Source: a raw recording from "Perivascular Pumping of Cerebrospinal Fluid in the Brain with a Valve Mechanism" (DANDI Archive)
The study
The authors imaged penetrating branches of the middle cerebral artery in living mice by two-photon microscopy at two depths (0 and 100 µm), with whisker air puffs used to study functional hyperemia, the blood-flow response to neural activity. The project asks how artery wall motion could pump cerebrospinal fluid along the spaces around these vessels.

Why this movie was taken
It is one of many recordings in the collection, not chosen for what it shows, and may be uneventful. The mouse is a 104-day-old male C57BL/6JRj. The depth of 100 µm comes from the session name; the file's stock description says 0 µm. FITC dye in the blood makes vessel lumens bright; vessel walls and cerebrospinal fluid are not labelled. The single grayscale panel shows the penetrating artery in cross-section, the round profile near the centre, with other vessels around it. Baseline is 0 to 30 s, air puffs 30 to 60 s and no stimulus 60 to 91 s (protocol timing). Each of the 180 frames averages 30 raw frames (about 0.5 s), so heartbeat pulsation is not resolved. Contrast is fixed; motion and bleaching are not corrected. The scale is not recorded, and the picture may be rotated or mirrored.

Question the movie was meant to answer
Does the width of the artery's lumen at this depth change between baseline, whisker stimulation and the period afterwards, and if so when and how?

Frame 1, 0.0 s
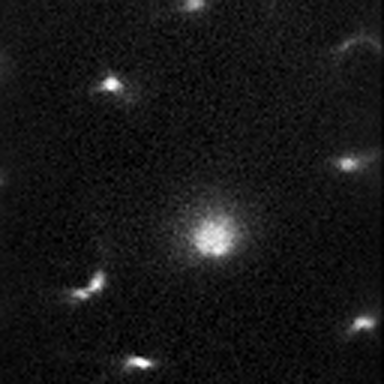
A penetrating arteriole is carrying blood from the surface branches of the middle cerebral artery down into the cortex, and here it is cut across about 100 µm below the surface. FITC-labelled plasma fills its lumen, so the round profile reports the blood column. The unlabelled wall, with its endothelium and ring of smooth muscle, and any fluid-filled space around it lie in the dark surround. Smooth muscle tone sets the lumen's width. In other work on the cortex, whisker stimulation excites neurons, whose signals, with contributions from astrocytes and endothelium, relax this muscle within a second or so and let more blood in. Such widening would also press on the perivascular space, which is why the authors want to know how far the wall moves.

At the start of baseline, before any air puff, the arteriole is open and perfused, with a compact, nearly circular lumen. Its dim skirt, broader on one side, is probably out-of-focus plasma from a vessel running slightly obliquely, and it makes that edge less certain. The small spots, short bent segments and faint arc around it are probably capillaries crossing the plane, also filled with plasma. One frame cannot show whether resting tone is steady or drifting.

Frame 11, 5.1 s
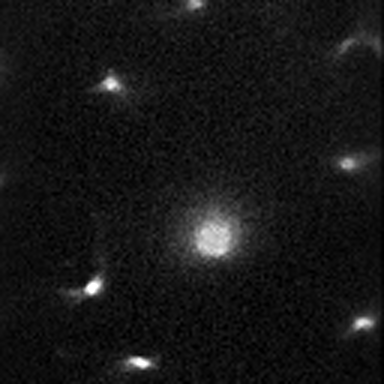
The arteriole is holding its resting tone. Its smooth muscle neither relaxes nor constricts enough to see over these first five seconds, and the plasma-filled lumen keeps the same width and round outline, with only frame-to-frame flicker at its edge. The broader, dim skirt on one side also persists, as expected if it comes from the vessel's oblique course rather than from a passing change. With no stimulus yet, this is the start of a baseline against which dilation can be judged, though five seconds is too short to exclude slow vasomotion, the spontaneous tone cycle that in other cortical arterioles takes roughly ten seconds.

The one lasting change is in a nearby capillary: within the first second its bent, two-part plasma segment becomes a bright spot with a fainter tail, and stays so. Red cells exclude the dye, so their distribution may have shifted in this narrow vessel, but a slight change in focal depth could look the same. The arteriole's width did not change with it.

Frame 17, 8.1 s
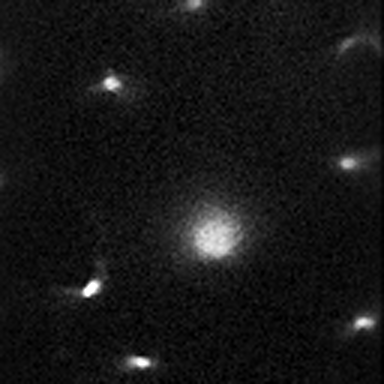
The arteriole seems to be dilating slightly on its own, more than 20 seconds before the first air puff. Its bright plasma core begins to widen from about 6.5 s, and by 8.1 s is roughly 6% wider than at 5.1 s, a small change but several times the flicker between frames. The smooth muscle ring is probably relaxing a little, either as the rising phase of vasomotion or because the mouse moved or became more aroused; nothing here separates these. Resting tone is therefore not perfectly fixed, and later stimulus responses must be judged against this drift.

The widening is uneven: the lumen edge farthest from the dim skirt moves least, while the core spreads more into the skirt and sideways. One wall may be more free to move, but a slight focal shift along an oblique vessel could look similar. Most other capillaries hold their place and form, so a small dilation remains the likelier main cause.

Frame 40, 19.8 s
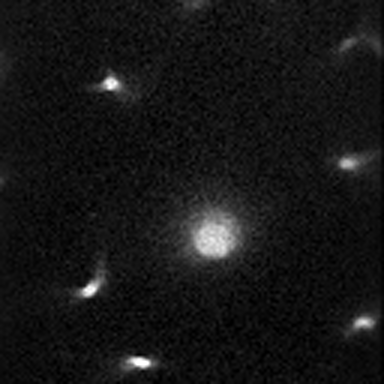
The arteriole's spontaneous dilation creeps on only slightly, peaks at about 8% above its 5 s width between 10 and 12 s, and then fades slowly. Its plasma core is still 6 to 7% wide at 16 s, and roughly half of the gain has gone by 19.8 s. Its smooth muscle has probably relaxed a little and is now regaining tone, over a rise and fall of more than ten seconds. One low, slow swell without a repeat cannot show whether this is a vasomotor cycle (around 0.1 Hz in other work, PMC11023696) or a brief shift in arousal.

Between 13.2 and 13.7 s, within a single frame, the nearby capillary's compact bright spot opens into a continuous bent plasma column and stays that way. Before this, a dark gap separated the spot from its dim tail, while the spot itself crept along the vessel. Other capillaries show no jump at that moment, so a general focal shift is unlikely. A slow or stalled blood cell that finally moved on is the more probable cause; brief spontaneous stalls of single capillaries occur in healthy mouse cortex (PMC12340613), but the cell itself is unlabelled. The arteriole stayed widened throughout, so the two need not share a cause.

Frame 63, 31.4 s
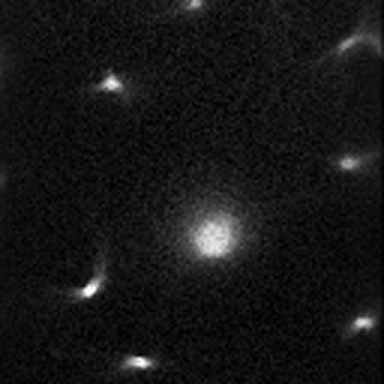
The arteriole loses the last few percent of its spontaneous widening by about 22 s, then holds a nearly steady tone to the end of baseline, and its smooth muscle shows no clear relaxation in the first second or so after air puffs were due to start at 30 s. From 22 to 31.4 s its plasma core varies by only one or two percent, no more than the flicker between frames. The earlier rise and fall does not repeat, which supports a single small fluctuation over regular vasomotion. This steadier stretch is the better reference for the coming response. In other work, arterioles start widening within about a second or two and peak over several seconds, so 1.4 s is too early to call this one unresponsive.

The arc-shaped capillary brightens by roughly two thirds from about 24 s and stays bright, without any matching change in the arteriole. The other capillaries keep their brightness and form, so more plasma in this one vessel is possible, although a small depth change could affect a vessel lying so nearly in the plane more than the others. The bent capillary keeps its continuous form.

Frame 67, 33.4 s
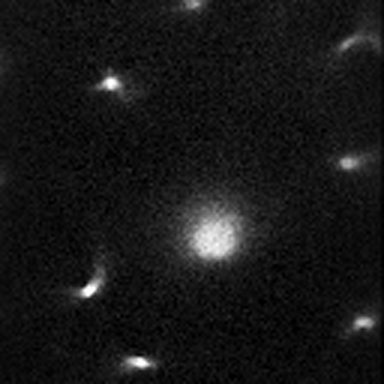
The arteriole is now starting to dilate, about two to three seconds after air puffs were due to begin. Its plasma core is little changed at 31.9 s, then widens at an accelerating pace from about 32.4 s and is a little over a tenth wider by 33.4 s. The smooth muscle ring is probably relaxing in response to whisker-driven neural activity; the onset fits functional hyperemia, if a little late. Within about a second and a half the gain already exceeds the slow spontaneous rise of about 8% near 10 s, which took several seconds to build, so this looks like a different kind of event.

The lumen again spreads most sideways and into the skirt, while the opposite edge moves outward by less. This repeats the earlier asymmetry, so it probably reflects the vessel's oblique course or a more freely moving wall. The arc-shaped capillary loses about a fifth of its brightness as dilation begins, through displaced depth or less plasma, but the other capillaries keep their form, which favours true dilation over a large focal shift.

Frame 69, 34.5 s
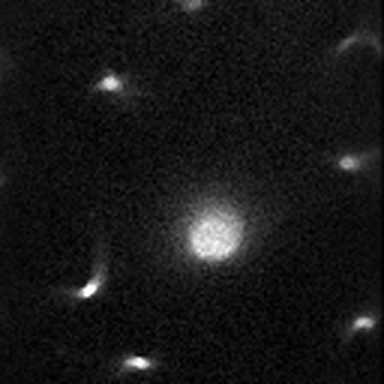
The arteriole keeps dilating, now about four seconds after air puffs were due to start. Its plasma core widens by another 13% or so from 33.4 to 34.5 s, with most of the gain already present at 34.0 s. Added to the earlier rise, the lumen is about a quarter wider than before the puffs, roughly three times the spontaneous fluctuation in baseline. A rise this large and fast, just after puff onset, makes a strong case for functional hyperemia, in which smooth muscle relaxes and lowers resistance to blood entering the cortex, though a startle, arousal or movement set off by the puffs could add to it.

The lumen expands all round. It moves furthest sideways and into the skirt, but the opposite edge also moves clearly outward, about half as far or a little more, so the whole wall is giving way. The arc-shaped capillary and the vessel at the field's edge dim, perhaps because the swelling artery displaces tissue slightly in depth. Several other capillaries hold their form and position, so dilation explains most of the widening.

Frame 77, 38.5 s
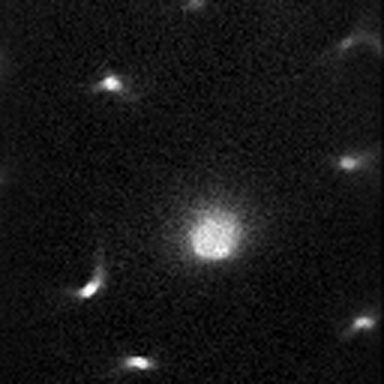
The arteriole has reached its peak and is beginning to regain tone while the air puffs are still scheduled to continue. Its plasma core stays near its widest, about a quarter above the width before the puffs, from 34.5 to about 36.5 s, then narrows gradually. By 38.5 s it is only 5 to 6% narrower than at 34.5 s and has given back roughly a quarter of the gain. An early peak followed by decline fits functional hyperemia in which neurons adapt to repeated puffs, or smooth muscle contracts again as the dilating signals fade. A brief arousal or movement response at puff onset could have the same time course. The size, about three times the baseline fluctuation, makes an unrelated spontaneous swing less likely.

The lumen draws in from all sides, most on the skirt side and least at the opposite edge, so narrowing reverses the pattern of widening. The bent capillary and most others keep their form. The vessel at the field's edge dims further, so a slight focal shift may contribute a little.

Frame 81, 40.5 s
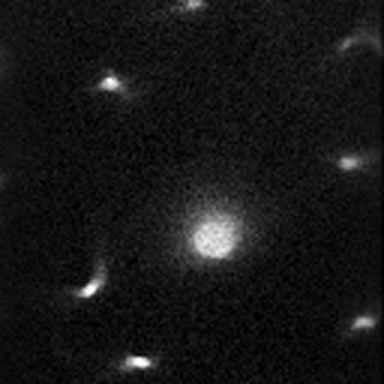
The arteriole continues to regain tone steadily while the air puffs are still scheduled. Its plasma core narrows step by step, by about 8% between 38.5 and 40.5 s, and has now lost more than half of the gain made since puff onset. The lumen is still roughly a tenth wider than before the puffs, so the smooth muscle remains partly relaxed but does not hold a large plateau. Neuronal adaptation or a brief arousal response at puff onset could both give this early, transient shape.

The lumen draws in all round, more on the skirt side and sideways than at the opposite edge. The vessel at the field's edge brightens by 40.0 to 40.5 s, whereas it dimmed during both the earlier widening and narrowing, so its brightness does not track lumen width in a consistent direction. Most capillaries keep their form, so a focal shift is not the main cause of the narrowing.

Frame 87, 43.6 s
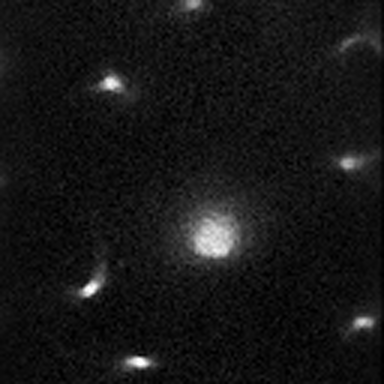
The arteriole goes on narrowing, although air puffs are still scheduled, and is now almost back to its resting tone. From 40.5 to 43.6 s its plasma core loses another 6% or so, more slowly than before, and ends only about 4% wider than before the puffs, with a round outline. The smooth muscle has therefore contracted again over about seven seconds, with no sign of a second rise or of constriction below resting width. This supports a brief response near puff onset over one sustained through stimulation. Adaptation of the neurons is one likely reason; in other mice, neuronal calcium peaked just after onset and declined through 30 s of whisker stimulation (PMC9780254). A short arousal response remains possible, and one trial cannot separate them.

The lumen's edge stays soft on the skirt side. The other vessels largely keep their form and place, so the narrowing is unlikely to be a focus change mistaken for wall motion.

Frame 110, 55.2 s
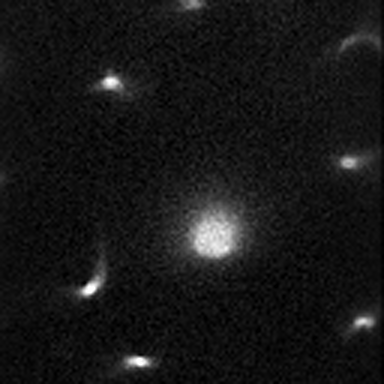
The arteriole settles back to its resting width by about 44.5 s and holds that tone for some ten seconds, with air puffs still scheduled; then its lumen suddenly starts to widen again. Its plasma core stays within one or two percent of the width before the puffs until 54.7 s, so there is no sustained dilation to match the continuing stimulus. This strengthens the case that the first response was transient, whether through neuronal adaptation or a brief arousal response.

At 55.2 s the core is about 12% wider than half a second before. This is ten times the flicker between frames and all edges move outward, most on the skirt side, so the smooth muscle is probably relaxing quickly once more, even though it rests on one frame. The rise is far faster than the slow swell in baseline and resembles the onset of the first response. A renewed response to the puffs, renewed arousal or movement, or a spontaneous fluctuation could each drive it. Other capillaries keep their form, so a focal shift is unlikely to be the main cause.

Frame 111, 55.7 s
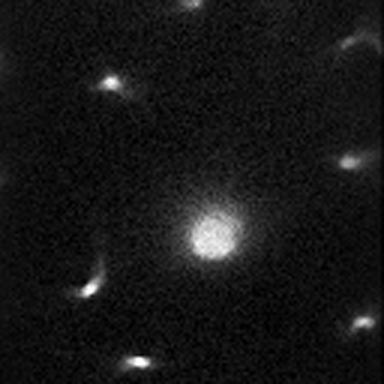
The arteriole goes on dilating fast, so the late widening is a real relaxation of smooth muscle rather than flicker. The plasma core is another 7 to 8% wider at 55.7 s than at 55.2 s, which makes it about a fifth wider than at 54.7 s, and it is evenly bright out to a rounder edge. Such a steep rise over one second matches the early response to the puffs and not the slow swell seen in baseline. It comes about 25 s into the scheduled puffs, long after the first response faded, so it may be a renewed response to stimulation, renewed arousal or a spontaneous fluctuation; the timing alone does not decide.

The edge opposite the skirt moves outward along with the others, as in a true widening of the whole vessel. The arc-shaped capillary again breaks into a brighter end and a dimmer remainder, probably through a small focal shift or passing red cells. Most other capillaries keep their form and place, which argues against a large focus change.

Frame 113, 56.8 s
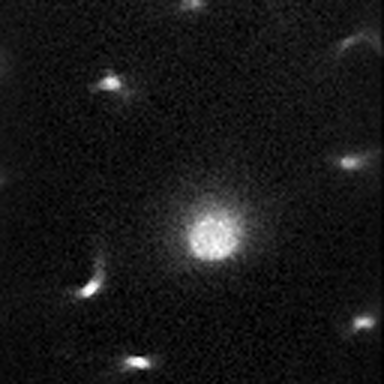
The arteriole reaches a second full dilation. Its plasma core widens by another 5% or so from 55.7 to 56.8 s, nearly all of it by 56.3 s, and then levels off. The lumen is now roughly a quarter wider than its resting width just before the rise, equal to the peak near puff onset and about three times the baseline fluctuation. A rise this large more than 25 s into scheduled puffs shows that the muscle could still relax fully, so the earlier decline was not a lasting loss of the vessel's ability to dilate. Because baseline held nothing of this size, a link to the puffs is plausible, either directly or through renewed arousal or whisking; in another recording from this mouse that appears to show the same artery, a second rise of similar size also begins about 20 s into the puffs. A spontaneous event cannot be excluded.

The core spreads most into the skirt and sideways, and the opposite edge also moves outward, by rather less. The bent capillary's tail fills in and the arc-shaped one becomes more even, but most capillaries stay in place, favouring true dilation.

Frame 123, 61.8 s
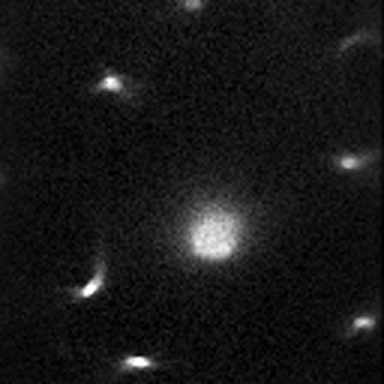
The arteriole stays widely dilated for several seconds, with its greatest width near 57.3 s, and begins to regain tone just after the scheduled end of the air puffs at 60 s. Its plasma core keeps close to its 56.8 s width, losing only one or two percent, until about 60.3 s, then narrows slightly to about 4% below it by 61.8 s. The lumen is still about a fifth wider than at rest, so the smooth muscle remains strongly relaxed.

Loss of whisker drive could let the muscle contract again, but a transient dilation fading by itself, as the first one did during the puffs, would look the same, and the narrowing begins too close to 60 s to tell them apart.

The core dims on its skirt side while the opposite edge draws in only slightly, again reversing the pattern of widening. The arc-shaped capillary dims and shortens over the same seconds, so a slight focal shift may contribute, although most other capillaries keep their place.

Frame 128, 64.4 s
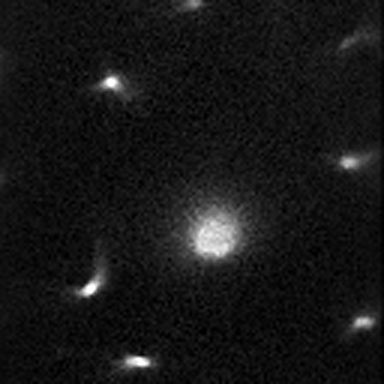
The arteriole goes on regaining tone in the first seconds after air puffs were due to end. Its plasma core narrows gradually, by about 6% from 61.8 to 64.4 s, and has now lost nearly half of the late gain. The smooth muscle is probably contracting gently, with no abrupt closure when stimulation stops and no constriction below resting width; the lumen is still more than a tenth wider than at rest. Such a gradual return fits fading of the late dilation, and its pace is similar to or slower than the return after the first peak. It cannot show whether the end of whisker drive, falling arousal or a self-limited response is responsible.

The lumen draws in from all sides, including the edge opposite the skirt, as expected when the whole muscle ring shortens. The bent capillary's tail becomes slightly fainter and more diffuse, possibly from a small focal shift or passing red cells. The other capillaries keep their place and form, so a large focus change is unlikely.

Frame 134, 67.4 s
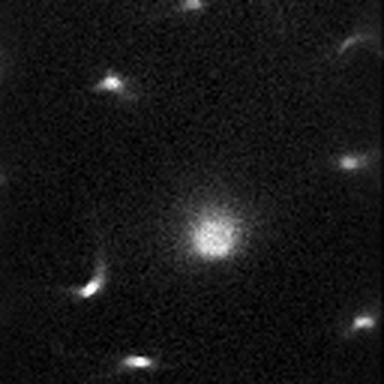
The arteriole keeps narrowing through the next three seconds and approaches its resting tone. Its plasma core loses roughly another 7% from 64.4 to 67.4 s, with a brief pause near 66 s, and ends only about 5% wider than before the puffs. The smooth muscle is probably still contracting gently. About seven seconds without scheduled stimulation have produced neither abrupt constriction nor a rebound dilation, which fits a gradual fading of the late dilation but still does not identify what drove it.

By 67.4 s the core's border has drawn in mainly on the skirt side and is softer there. The arc-shaped capillary becomes sharper and more continuous along its visible limb, while the bent one keeps its form. A slight focal shift probably accounts for the capillary's change, though altered red cell content could contribute.

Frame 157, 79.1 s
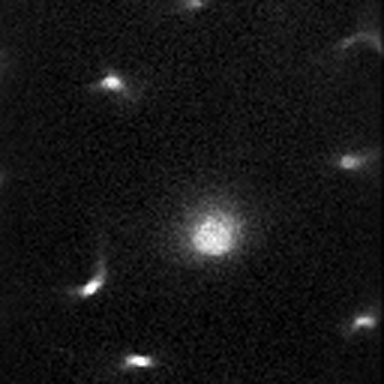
The arteriole completes its return to resting tone by about 71 s and then holds it nearly steady through this longer unstimulated stretch. Its plasma core narrows by a further 4 to 5% between 67.4 and 71.5 s, is one to three percent wider at 73 to 77 s, and at 79.1 s lies close to its width before the puffs. The late back-and-forth is flicker or very small tone changes rather than a trend. The whole decline from the late peak has taken more than ten seconds. Nearly 20 seconds after the puffs were due to end, there is no rebound dilation or clear post-stimulus constriction. No rise like those that began near 32 s and 55 s has occurred without stimulation.

The arc-shaped capillary changes more lastingly: from 71.5 to 73 s plasma brightens along its far limb, so that its whole arch is visible, while its formerly brightest part dims slightly. A small focal shift probably exposes more of its path, though red cells may also have redistributed. Most other capillaries keep their form, so a large shift hiding wall motion is unlikely.

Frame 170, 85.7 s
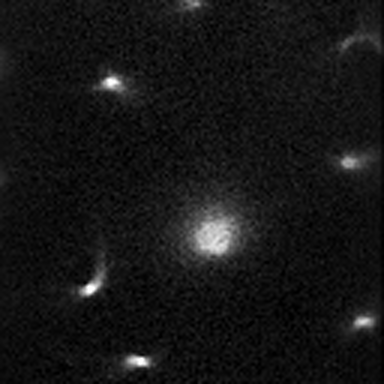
The arteriole keeps a nearly steady tone to about 26 s after the air puffs were due to end. Its plasma core stays round and becomes perhaps 3% narrower between 79.1 and 85.7 s, ending about 2 to 3% below its width before the puffs. A change this small is close to the flicker and to the percent-level wandering seen at rest, so it is at most a slight gain in smooth muscle tone and not a clear post-stimulus constriction. The late dilation has faded to a stable state, and no new dilation has appeared without stimulation. The slow swell of baseline has not recurred at its former size either, which fits an occasional fluctuation better than a regular vasomotor cycle.

The arc-shaped capillary still shows plasma along its whole arch, and the bent capillary keeps its form, with only small changes along its tail. The surrounding vessels drift together very slightly but keep their shapes, so the steady lumen is unlikely to be wall motion hidden by a focal shift.

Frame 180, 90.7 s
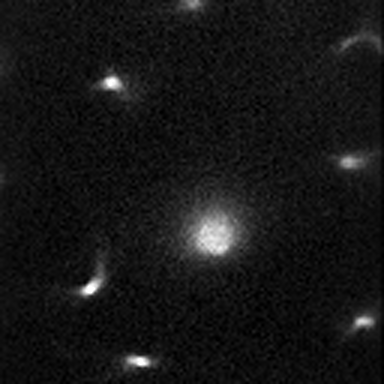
The arteriole keeps its resting tone to the end of the recording, about 31 s after the air puffs were due to stop. Its plasma core stays round and within one or two percent of its width before the puffs from 86 to 90.7 s, so smooth muscle contraction and relaxation remain balanced, with neither rebound dilation nor post-stimulus constriction. The arc-shaped and bent capillaries keep their form.

Over the whole movie, the lumen widened by about a quarter twice, both times during the scheduled puffs: once within seconds of puff onset, and once late in the puff period, fading after its end. Baseline held only a slow swell of about 8%, and the period afterwards held no new rise. The first large dilation has the timing and size of functional hyperemia. The second is probably linked to stimulation too, but its long delay leaves room for renewed arousal or movement, and a single trial cannot separate these. Any accompanying movement of cerebrospinal fluid remains unseen, because neither the wall nor the fluid is labelled.

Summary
The penetrating arteriole carries blood from the cortical surface into deeper tissue, and its smooth muscle sets lumen width and therefore resistance to flow. FITC-labelled plasma reports that width. Before stimulation the muscle was nearly, but not perfectly, steady: the lumen swelled slowly by about 8%, peaking at 10 to 12 s, and was back at rest by about 22 s. After the puffs were due at 30 s it widened quickly from about 32.4 s, stood about a quarter above its pre-puff width from 34.5 to 36.5 s, lost half of that by 40.5 s and was at rest by about 44.5 s while puffs were still scheduled. A second rise of the same size began abruptly at about 55 s, peaked near 57 s, held until about 60 s and faded gradually to rest by about 71 s. Tone then varied by only a few percent to 90.7 s, without rebound or clear constriction. Relaxation of smooth muscle probably caused each rise, because the wall moved outward all round while most neighbouring capillaries kept their place and form.

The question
Yes, the lumen changes width, but not as three distinct levels. Baseline: steady apart from the slow 8% swell. Scheduled puffs: two separate dilations of about 25%, the first peaking 4.5 to 6.5 s after puff onset, the second starting 25 s after it, with a return to resting width between. Afterwards: a gradual narrowing over about ten seconds, then resting width. Both large rises are about three times the baseline swell and neither recurs without puffs, so a link to stimulation is likely, most clearly for the first. Other 100 µm recordings in this collection also stay nearly steady in baseline and dilate more than once in or just after the puff period, including one of apparently the same artery with peaks near 35 and 53 s. That supports the link but does not separate whisker drive from puff-evoked arousal or movement. The lumen edge is blurred, absolute scale is unknown and puff times come from the protocol.

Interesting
1. The response to 30 s of puffs is two transient dilations rather than a plateau. In awake mice elsewhere, neuronal calcium declined during 30 s of whisker stimulation while arteriole dilation progressed with a later, astrocyte-dependent component (PMC9780254); a full return to rest between two peaks differs from that and may reflect renewed whisking, arousal or interrupted puffs. Confidence in the two peaks is high, in their cause low. Recorded puff times, whisking, pupil and locomotion, with sham trials, would test this.

2. The lumen widens furthest sideways and toward its dim skirt, while the opposite edge moves roughly half to two thirds as far. One wall may be freer to move, which would displace perivascular fluid unevenly, but an oblique vessel could look the same. Confidence is low to moderate. Fast z-stacks with labelled wall and cerebrospinal fluid would separate these.

3. One capillary opens with its plasma column interrupted, then becomes continuous within a single frame at 13.7 s and stays so, while its neighbours do not jump. A slow or stalled blood cell being released is the likelier explanation than a focal shift; transient stalls of single capillaries are known in healthy mouse cortex (PMC12340613). In the other recording of this field the same segment starts interrupted and opens in one frame at about 8.6 s, so it may be a site prone to stalling. Confidence is moderate. Line scans of red cell flow would decide.

